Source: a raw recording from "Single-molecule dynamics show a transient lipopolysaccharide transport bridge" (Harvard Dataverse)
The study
The authors label one Lpt subunit at a time (LptA, B, C, D or E) in bacteria, inferred to be live Escherichia coli, and film single molecules by TIRF, which lights only the side of each cell next to the coverslip. These proteins carry LPS from the inner to the outer membrane. Other recordings use LptC variants, an LptC-LptA fusion or LpxC inhibition.

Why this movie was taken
It is one of many fast recordings collected for tracking each subunit in untreated cells; the file name says exponential. Yellow to white is dye-labelled LptA, the periplasmic subunit (tag and dye unknown). Blue is one inverted phase-contrast still of the cell bodies, taken about 14 s earlier and repeated in every frame, so it cannot show change and may be slightly offset. No stimulus is recorded. 150 frames, 0.10 s apart, the first 15.2 s of a 51 s recording; 30.7 µm spot-rich crop, 0.080 µm per pixel, smoothed, static background subtracted, fixed contrast, no bleach or drift correction. Spots can also vanish by bleaching, blinking or leaving the lit zone; some may be dye on the glass.

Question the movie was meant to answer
How do individual LptA molecules behave in untreated cells: where do spots appear, do they move or stay in place, and for how long?

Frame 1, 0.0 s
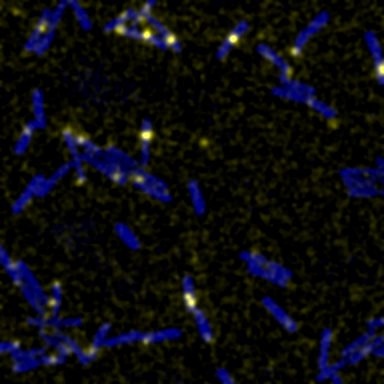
These rod-shaped bacteria, probably E. coli, must keep delivering LPS to their outer membrane as they grow. From other work, LptB2FG in the inner membrane uses ATP to extract LPS and push it onto LptC; LptA then carries it across the periplasm to the LptD-LptE translocon, which inserts it into the outer leaflet. LptA is the soluble link: joined to LptC and LptD it completes a protein bridge, while unbound copies should diffuse through the periplasm. A bridged LptA should therefore stay nearly still, whereas a free one should wander or blur out within a frame. The recording probes which of these states LptA occupies, and for how long.

At this first moment, labelled LptA appears as a few compact spots per cell at most, and several cells show none, which reflects sparse labelling or detection rather than absent transport. Spots lie along the cell bodies as well as near poles and cell junctions, so no single site is obvious. Their compactness suggests these molecules are confined during the exposure, probably by binding, but one frame cannot show that. The brightest, such as that on the small upright cell, may hold more than one dye. A fainter isolated spot lies away from any cell, probably dye on the glass, and warns that stillness alone does not prove bridge assembly.

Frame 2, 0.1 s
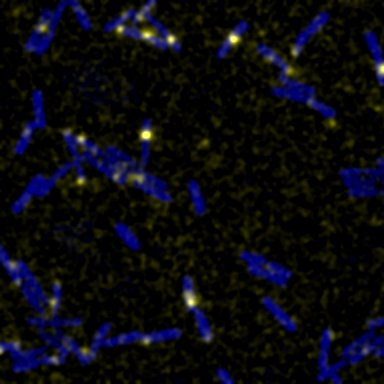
Most of the bright LptA molecules are being held in place. The spots on the small upright cell, the short isolated rod and the triangular group of cells reappear at the same positions 0.1 s later. From other work, free GFP in the E. coli periplasm diffuses at a few µm²/s, so an unbound protein of that kind would typically stray about a micrometre in this time, a large part of a cell length. Staying put therefore favours LptA attached to something slow, probably LptC or LptD in a bridge, although binding to one partner alone would look the same. Two frames cannot give a lifetime.

In the clumped cells, the LptA signal between two existing spots looks more diffuse. That could be a mobile molecule smeared during the exposure, but it is faint enough to be flicker. The spot away from any cell has also dimmed, so small brightness changes here should not be read as unbinding.

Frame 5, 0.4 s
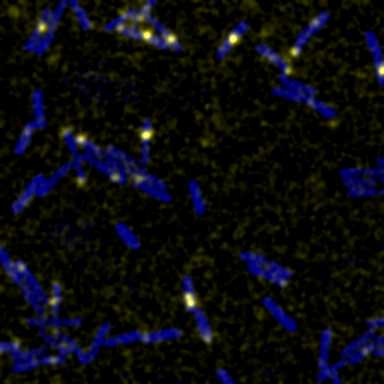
Much of the bright LptA remains held in place, now for at least 0.4 s from the start. The molecules in the small upright cell, the short isolated rod and two sites in the triangular group stay put in every frame. A freely diffusing periplasmic protein would probably have spread over much of a cell by now, so the case for attachment to an Lpt partner grows stronger. Most of these spots are still present, so their lifetimes remain open.

Not every site lasts. LptA at the junction of two cells in the lower clump dims within 0.1 s and is lost by 0.3 s, and the spot at one corner of the triangle fades sharply without a visible track leading away. Either could be a bridge releasing LptA, which would then blur out, but bleaching or blinking would look the same. The diffuse signal in the large clump fluctuates without forming a path, so it gives no clear evidence of a mobile molecule.

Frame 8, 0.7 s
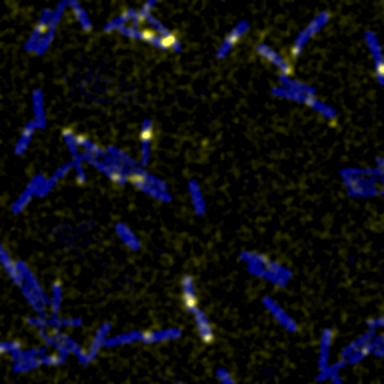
LptA occupancy is now changing at individual sites, while other molecules stay held. At the cell end in the triangular group, signal beside the steady spot rises abruptly at 0.6 s and persists at 0.7 s, making the spot brighter and elongated along the cell. In the end-to-end pair, LptA at the outer pole of one cell also nearly doubles at 0.6 s and holds. In each case a further LptA has probably become visible within a few hundred nanometres of the first. A wandering molecule captured by an Lpt partner would look like this, because it would be blurred until it bound; a dye recovering from a dark state, or one moving into the lit zone, would too. No approach path is visible.

The short isolated rod shows the reverse: its spot dims at 0.6 s and is weaker still at 0.7 s, without moving. Release would fit, but so would loss of one of several dyes. LptA in the small upright cell and at the triangle's middle site remains held for at least 0.7 s. The faint cell-free spot fluctuates by up to about half without vanishing, so modest brightness changes need not mean binding or release.

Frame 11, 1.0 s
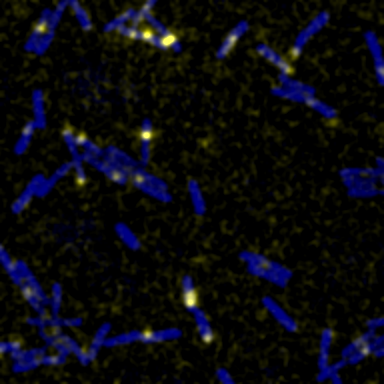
LptA occupancy keeps changing at some sites while other molecules stay bound. In the upper cell of the end-to-end pair, signal beside the steady spot near the junction strengthens, clearly by 1.0 s, and stretches along the cell, while the faint signal at the far pole disappears. A mobile LptA captured near one already held would do this, but no connected track links the two places, so separate blinking or bleaching remains possible. Fainter signal in its partner cell shifts between frames and is gone from the cell body by 1.0 s, again hinting at mobile LptA.

In the triangular group, a third spot appears at 0.9 s and weakens by 1.0 s, while its neighbours hold. The cell at the field's edge loses most of its bright LptA between 0.8 and 1.0 s without visible movement, consistent with release or bleaching. LptA in the small upright cell and at the triangle's middle site has now stayed put for at least 1.0 s, making very brief collisions with Lpt partners an unlikely explanation for those spots.

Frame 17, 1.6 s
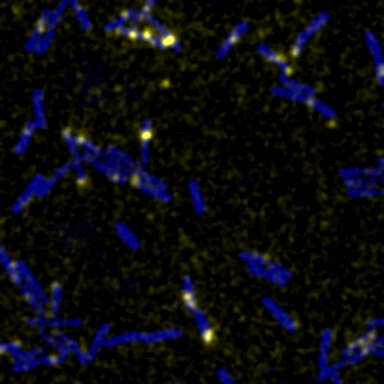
LptA occupancy turns over in opposite directions within the end-to-end pair. In the upper cell, the LptA cluster near the junction stays elongated and its brightest point shifts by a few hundred nanometres, then it is much weaker by 1.6 s. Two or more tethered molecules blinking in turn, then releasing or bleaching, would fit better than one free molecule. In the partner cell, LptA at the outer pole strengthens, with a brief second spot beside it at 1.4 s. That could be capture of a mobile copy close to one already held. Transfer between the cells would need a still-continuous periplasm, and no track shows it.

The horizontal cell loses its steady LptA between 1.2 and 1.4 s, in place, as release or bleaching would give. The triangle's third spot, which had weakened at 1.0 s, is bright again at the same site, so that dip was not lasting release. LptA in the small upright cell has now been held for at least 1.6 s.

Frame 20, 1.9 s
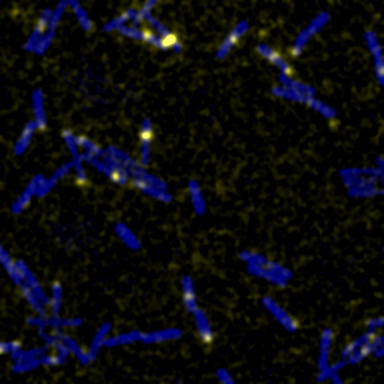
LptA occupancy rises at one site in the large clump while a neighbouring site empties. The fainter spot on the clump's edge brightens in place from 1.7 s and is strong and compact by 1.9 s, as capture of a mobile copy by an Lpt partner would give. Over the same frames, LptA about 1.7 µm away fades. A free periplasmic protein could cover that distance between frames, but the growing site already held signal at 1.6 s, and the two may lie in different cells, so independent blinking, release or bleaching is just as plausible.

The triangle's third spot, which had recovered earlier, weakens at 1.8 s and is gone at 1.9 s without moving, while its neighbours stay occupied. LptA at the partner cell's outer pole also dims in place, so its earlier gain was short-lived. LptA in the small upright cell remains held, now for at least 1.9 s. A cell-free spot flares at 1.7 s and vanishes by 1.8 s, so such brief changes do not by themselves show unbinding.

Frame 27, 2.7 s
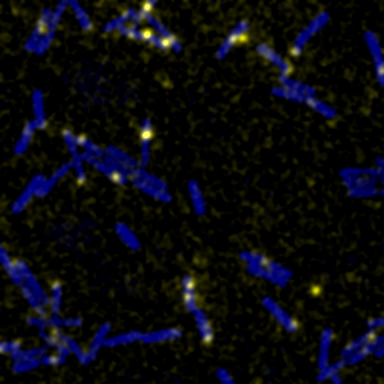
The upper cell of the end-to-end pair now gives the clearest hint yet of LptA moving between holding sites. LptA near the junction is compact at 2.0 s, becomes a streak reaching toward the far pole at 2.1 s, then resolves into two spots about 1 µm apart at 2.2 s. The polar signal fades by 2.4 s and returns at 2.7 s. A mobile copy briefly caught at the pole would do this, and 0.1 s is ample for free diffusion, but two fixed dyes blinking separately remain possible.

In the triangular group, the brightened cell-end cluster weakens in place, probably by release or bleaching of one copy. The middle site gains about a third in brightness from 2.1 to 2.4 s and is back to its earlier level by 2.6 s, so any extra copy there stayed under half a second. LptA appears at another corner at 2.6 s. A lasting second spot beside the short isolated rod falls at its outline's edge, so it may be dye on glass, like the new cell-free spot.

LptA in the small upright cell stays held for at least 2.7 s, consistent with stable attachment.

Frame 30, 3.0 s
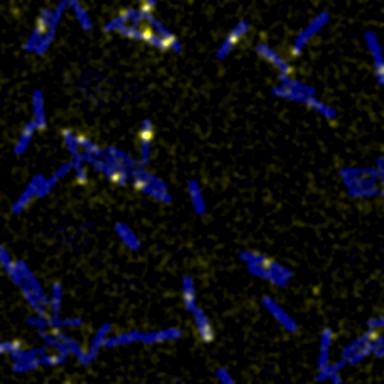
LptA at the far pole of the end-to-end pair's upper cell is not held for long: the signal seen at 2.7 s is gone at 2.8 s, while LptA near the junction stays. Its brief visits contrast with the steadier site, as a short-lived catch by an Lpt partner would, though a blinking dye still fits. An isolated rod likewise loses its polar LptA within one frame. In the partner cell, two spots near the outer pole separate, blur together and partly separate again, so more than one tethered copy is likely.

The large clump gains a compact LptA spot at 3.0 s about 2 µm from the occupied edge site, which remains filled; one frame cannot establish capture. The extra spot beside the short rod fades by 2.9 s as the rod's own spot strengthens, but no track links them. The cell-free dye also drops sharply at 3.0 s after three steady frames, showing that abrupt loss need not mean unbinding. LptA in the small upright cell is still held at 3.0 s.

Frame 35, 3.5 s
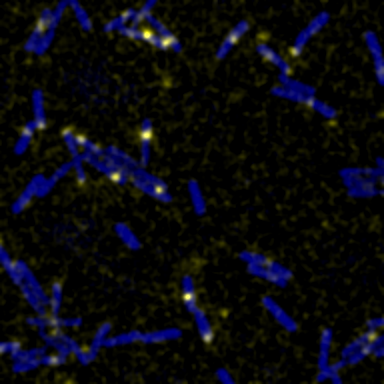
One LptA in the large clump may be leaving one holding site and being caught at another, the best candidate for a full exchange so far. The spot that appeared at 3.0 s stays compact and brightens at 3.1 s, spreads into weak signal at 3.2 s, and is only a faint smear closer to the clump's end at 3.3 s. A compact spot then forms about 1.5 µm away at 3.4 s and holds at 3.5 s. Release from an Lpt partner, brief periplasmic diffusion and recapture would give this order, but two molecules blinking in turn, perhaps in neighbouring cells, could too.

In the end-to-end pair's upper cell, LptA near the junction brightens in place to a peak at 3.3 s, then partly dims, as if a second copy joined briefly or a dye fluctuated. The triangle's upper corner holds LptA through 3.4 s, then loses it within one frame, by release or bleaching. LptA in the small upright cell is still held at 3.5 s.

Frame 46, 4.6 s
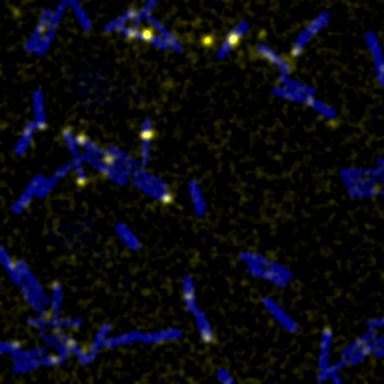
One LptA in the large clump may be bound yet mobile, a state the earlier notes did not show. A compact spot appears at 4.0-4.1 s and shifts in steps of a few tenths of a micrometre to about 1 µm away by 4.6 s. It nearly disappears at 4.5 s, so the track is broken just before its end. LptA attached to LptC or LptB2FG would probably creep like this within the inner membrane, although several dyes blinking along the clump could imitate it.

The two other sites in the clump empty. The edge site is lost by 3.6 s. At the clump's end, LptA fixed until 4.1 s gives way to weaker signal about 0.7 µm further on at 4.2-4.4 s, and a bright spot lies at the adjacent pole at 4.6 s. A copy released and caught nearer the pole would give this order, but the site is blank at 4.5 s.

In the end-to-end pair's upper cell, LptA near the junction had stayed at one place since 1.6 s; it fades at 4.6 s while a fainter spot forms about 1 µm away at the junction itself. Both are visible at 4.5 s, so this is not a simple transfer. The triangle's cell-end cluster is lost by 3.6 s, in place. LptA in the small upright cell is still held at 4.6 s, as is the triangle's middle site.

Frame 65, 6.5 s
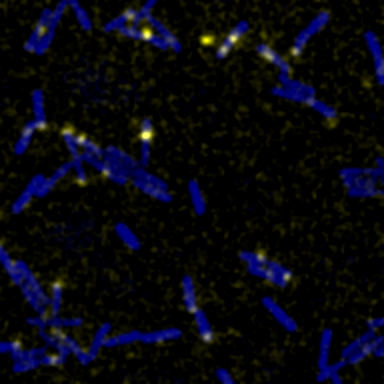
LptA is newly caught in a cell pair that was nearly empty, but no site there keeps it for long. A bright spot appears inside the pair at 5.4-5.5 s and is gone by 5.7 s, when weaker signal lies nearer one end and lasts to 6.1 s. From 6.2 s a separate spot forms about 0.6 µm away at that end, together with a second LptA along the edge. The end signals could be successive catches of one copy or separate dyes lighting up in turn. The edge LptA behaves differently: it is lit in every frame while it shifts about 0.6 µm along the cell by 6.5 s, as a copy carried by a membrane-mobile Lpt partner would.

In the large clump, LptA at the adjacent pole is gone by 4.7 s and the creeping copy by 4.9 s, so that polar stay was brief, ended by release or bleaching. In the short isolated rod, LptA dims in place and brightens again, then a second spot appears near its pole at 6.5 s.

LptA in the small upright cell and at the triangle's middle site is still held at 6.5 s. However, the cell-free spot beside the short rod has also stayed fixed since about 3.9 s, and another reappears at one place, so neither persistence nor return alone proves a bridge.

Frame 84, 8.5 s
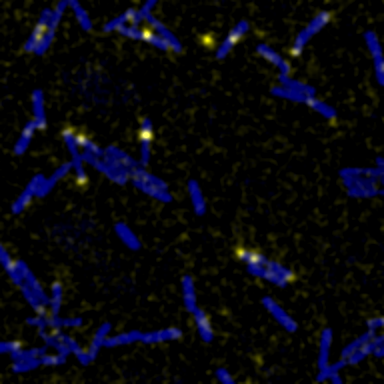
LptA in the cell pair now goes from creeping to held. The edge copy that appeared at 6.2 s keeps shifting in steps of 0.1-0.35 µm per frame, lit throughout, until by 7.0 s it lies about 1 µm from where it started. It then settles and stays within a few tenths of a micrometre until 8.5 s. LptA riding a membrane-mobile Lpt partner and then joining something anchored, such as LptD in a bridge, would behave like this; it is the best continuous track so far, although switching between neighbouring dyes cannot be excluded. From 6.8 s a second bright spot sits at a pole about 1.4 µm away. It is fixed, as a bridge would be, although its place at the outline's edge leaves dye on glass possible. The opposite end empties, then refills by 8.2 s, so its stay was not continuous.

In the end-to-end pair, LptA at the outer pole, occupied since 0.6 s, doubles by 7.5 s and is lost by 7.9 s, when weak, spread-out signal fills the upper cell. Released LptA could look like this, but crossing between the cells is unproven. A rod nearby holds a compact spot from 8.0 to 8.4 s, gone by 8.5 s: perhaps brief capture. LptA in the small upright cell and at the triangle's middle site is still held.

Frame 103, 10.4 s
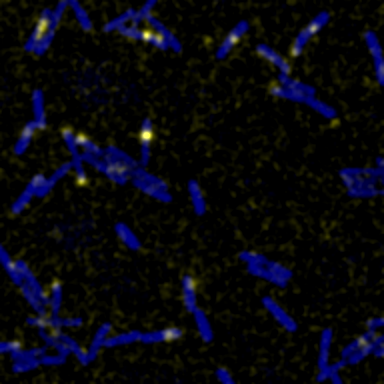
LptA empties from the cell pair over this interval. The copy that had crept and settled is gone by 8.7 s, while the polar one stays fixed through 9.8 s and is lost within one frame, by 9.9 s. The opposite end refills at 9.8 s, while the polar copy is still lit, then clears by 10.3 s, so this is not a simple transfer. Release from Lpt partners would do this, but cell-free dyes also vanish over the same seconds, so bleaching or blinking fits equally well.

In the rod with LptA at both poles, one polar copy stays put through 9.1 s, then LptA lies almost 1 µm further inward by 9.3 s and holds there, shifting only about 0.3 µm more by 10.4 s. The change takes one or two frames, with only weak signal between, so it looks like a jump between two holding sites and not a steady creep. Release, fast periplasmic diffusion and recapture would give this, though a second dye lighting up as the first goes dark could mimic it.

The large clump briefly shows several LptA spots at 8.8 s, fewer and fainter at 9.1 s and none there by 9.4 s; diffuse signal at 10.4 s may be mobile LptA. LptA in the small upright cell and at the triangle's middle site is still held.

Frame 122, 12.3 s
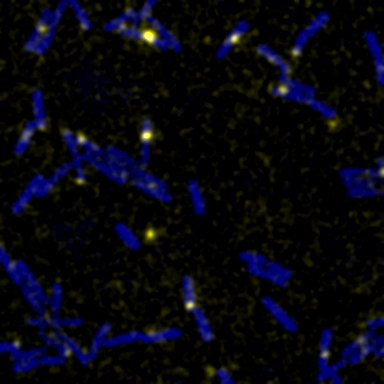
LptA is newly held at the junction of the end-to-end pair. Signal at the upper cell's far pole comes and goes until 11.1 s, then a compact bright spot appears about 1.8 µm away at 11.5 s and stays through 12.3 s. Weaker, spread-out signal fills the upper cell at 11.7 to 12.1 s, so mobile and captured copies may coexist there. Recapture of the polar copy is possible, but the pair looks almost empty from 11.2 to 11.4 s and a newly lit dye fits too. The spot lies within about 0.2 µm of the site that held LptA from 0.0 to 1.5 s, so a lasting docking site may have been refilled.

Elsewhere retention is brief. In the large clump, diffuse signal gives way to compact spots at 11.0 s, gone by 11.2 s. The rod's LptA is gone from its inner site by 10.5 s, with weak signal back near the original pole at 10.7 s, in keeping with short catches at separate places.

The triangle's middle site remains occupied and brightens, and LptA in the small upright cell is still held at unchanged brightness. A cell-free spot that appears by 10.7 s is just as persistent.

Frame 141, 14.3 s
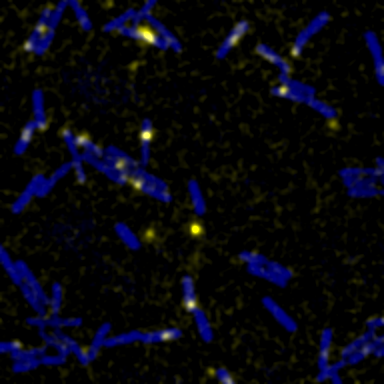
LptA alternates between held and spread-out states in the end cell of the horizontal chain. A compact spot forms at 12.4 s, brightens and broadens at 12.6-12.8 s while shifting about 0.6 µm, and holds until 13.2 s. It is only a weak smear toward the pole at 13.3 s and nearly absent at 13.4 s, then compact again at 13.5 s about 0.9 µm further on, where it holds until 13.8 s. The cell looks empty from 13.9 to 14.1 s, shows diffuse signal at 14.2 s, and has compact LptA back at the inner site at 14.3 s. Repeated short catches by Lpt partners, separated by free diffusion, would give this order of compact, smeared and compact, although several blinking dyes could too, and no frame connects the two sites.

Other copies stay longer. LptA at the end-to-end pair's junction has been seen there since 11.5 s, fluctuating but fixed. The large clump regains LptA by 13.1 s and keeps it through 14.3 s, when a second spot appears about 2 µm away.

LptA in the small upright cell and at the triangle's middle site is still held, so stays range from under a second to over 14 s, if each is one molecule. The brightest newcomer at 14.3 s lies off any cell, probably dye on glass.

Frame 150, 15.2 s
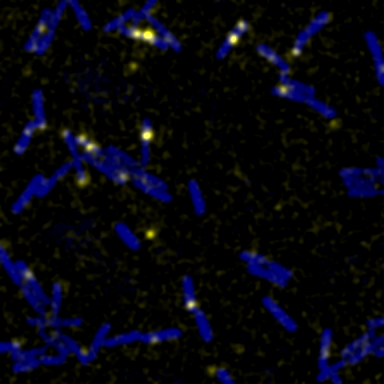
LptA keeps entering and leaving holding sites while a minority stays put. In the large clump, a compact spot holds position through 14.6 s, stretches along the cell at 14.7 s, lies about 0.7 µm further on by 14.8 s and is lost by 15.1 s. A bound copy shifting and then detaching would do this, but two dyes blinking is equally possible. Another site nearly 2 µm away, faintly lit since 14.4 s, brightens at 14.8 s while the first is still lit, so this is not a simple transfer.

The horizontal chain's end cell looks nearly empty, then LptA is held about 1 µm further inward from 14.9 s, weakening by 15.2 s. This extends the earlier catch-and-release pattern. The triangle gains a second LptA beside its middle site from 14.6 s, which wanders by a few tenths of a micrometre, and the nearby rod now holds two.

LptA at the end-to-end pair's junction has lasted 3.7 s. Five sites have been occupied in every frame for about 15 s: the small upright cell, the triangle's middle site, the short isolated rod (with large brightness changes), the inner pole of the upper-right rod and the narrow end of the large clump. Their true lifetimes remain unmeasured. The bright cell-free spot vanished by 14.5 s, so loss alone still cannot mean unbinding.

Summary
LptA is the periplasmic link in LPS delivery. From other work, LptB2FG extracts LPS and passes it via LptC to LptA, which bridges to LptD-LptE in the outer membrane (PMC8727689). Over 15.2 s, sparse labelled copies showed behaviour from long retention to sub-second visits. Five sites were occupied in every frame, including those in the small upright cell and at the triangle's middle site, as attachment to slow partners would give. Other sites filled and emptied: the triangle's cell-end cluster gained signal at 0.6 s and was gone by 3.6 s, the cell pair filled from 5.4 s and largely emptied by 10.3 s, and LptA held at the end-to-end pair's junction from 11.5 s. In the cell pair, one compact LptA shifted about 1 µm from 6.2 to 7.0 s, lit in every frame, then settled until 8.6 s. Weak, spread-out signal at 7.9 and 11.7–12.1 s may be mobile copies. LPS itself was not imaged, so transport can only be inferred.

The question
Partly answered. LptA appears along cell bodies, near poles and at junctions, with no exclusive site. Most compact copies that last half a second or more stay in place, within about 0.07 µm over 0.4 s, no more than localisation error. Others seem to move or be recaptured (2.0–2.2, 3.0–3.5, 4.0–4.6, 6.2–7.0, 9.1–9.3 and 13.2–13.5 s), but blinking of separate dyes could imitate each case. Visible stays run from 0.1–0.2 s to at least 15.2 s, the longest cut off at both ends. Binding lifetimes are not established: signal over the cells falls by about a third without bleach correction, single copies are unproven, and cell-free spots also persist and vanish. The upright cell's spot is about as bright and as still as the strongest cell-free spot, so dye stuck beneath that cell is not excluded. Fast, free LptA would blur and be undercounted.

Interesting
First, held LptA behaves like an outer-membrane component. In companion recordings, tracked the same way, the few LptE spots were just as still, whereas LptC wandered about 0.25 µm in 0.4 s, although its crowded field inflates that value. Binding to LptC alone should therefore look mobile, so still LptA is probably anchored through LptD, perhaps in a complete bridge. Confidence is moderate. Depleting LptD, or two-colour imaging with LptC and LptD, should decide.

Second, some LptA stays compact while shifting (6.2–7.0 s, less surely 4.0–4.6 s), perhaps riding on LptC or LptB2FG without an outer-membrane anchor; stopping at 7.0 s could be that anchor forming. In other work, a single-helix inner-membrane protein diffused at about 0.4 µm²/s (PMC4276291), ample for this. Confidence is low. Such tracks should become commoner if LptD is depleted.

Third, LptA signal returns to nearly the same places. The end-to-end pair's junction site is filled from 0.0 to 1.5 s and again, within about 0.2 µm, from 11.5 s; the triangle's third spot at 1.0 s has a counterpart within about 0.3 µm at 15.2 s. Long-lived docking sites could recapture LptA, but one blinking dye could too. Confidence is low to moderate. Blinking measured on fixed cells would test it.

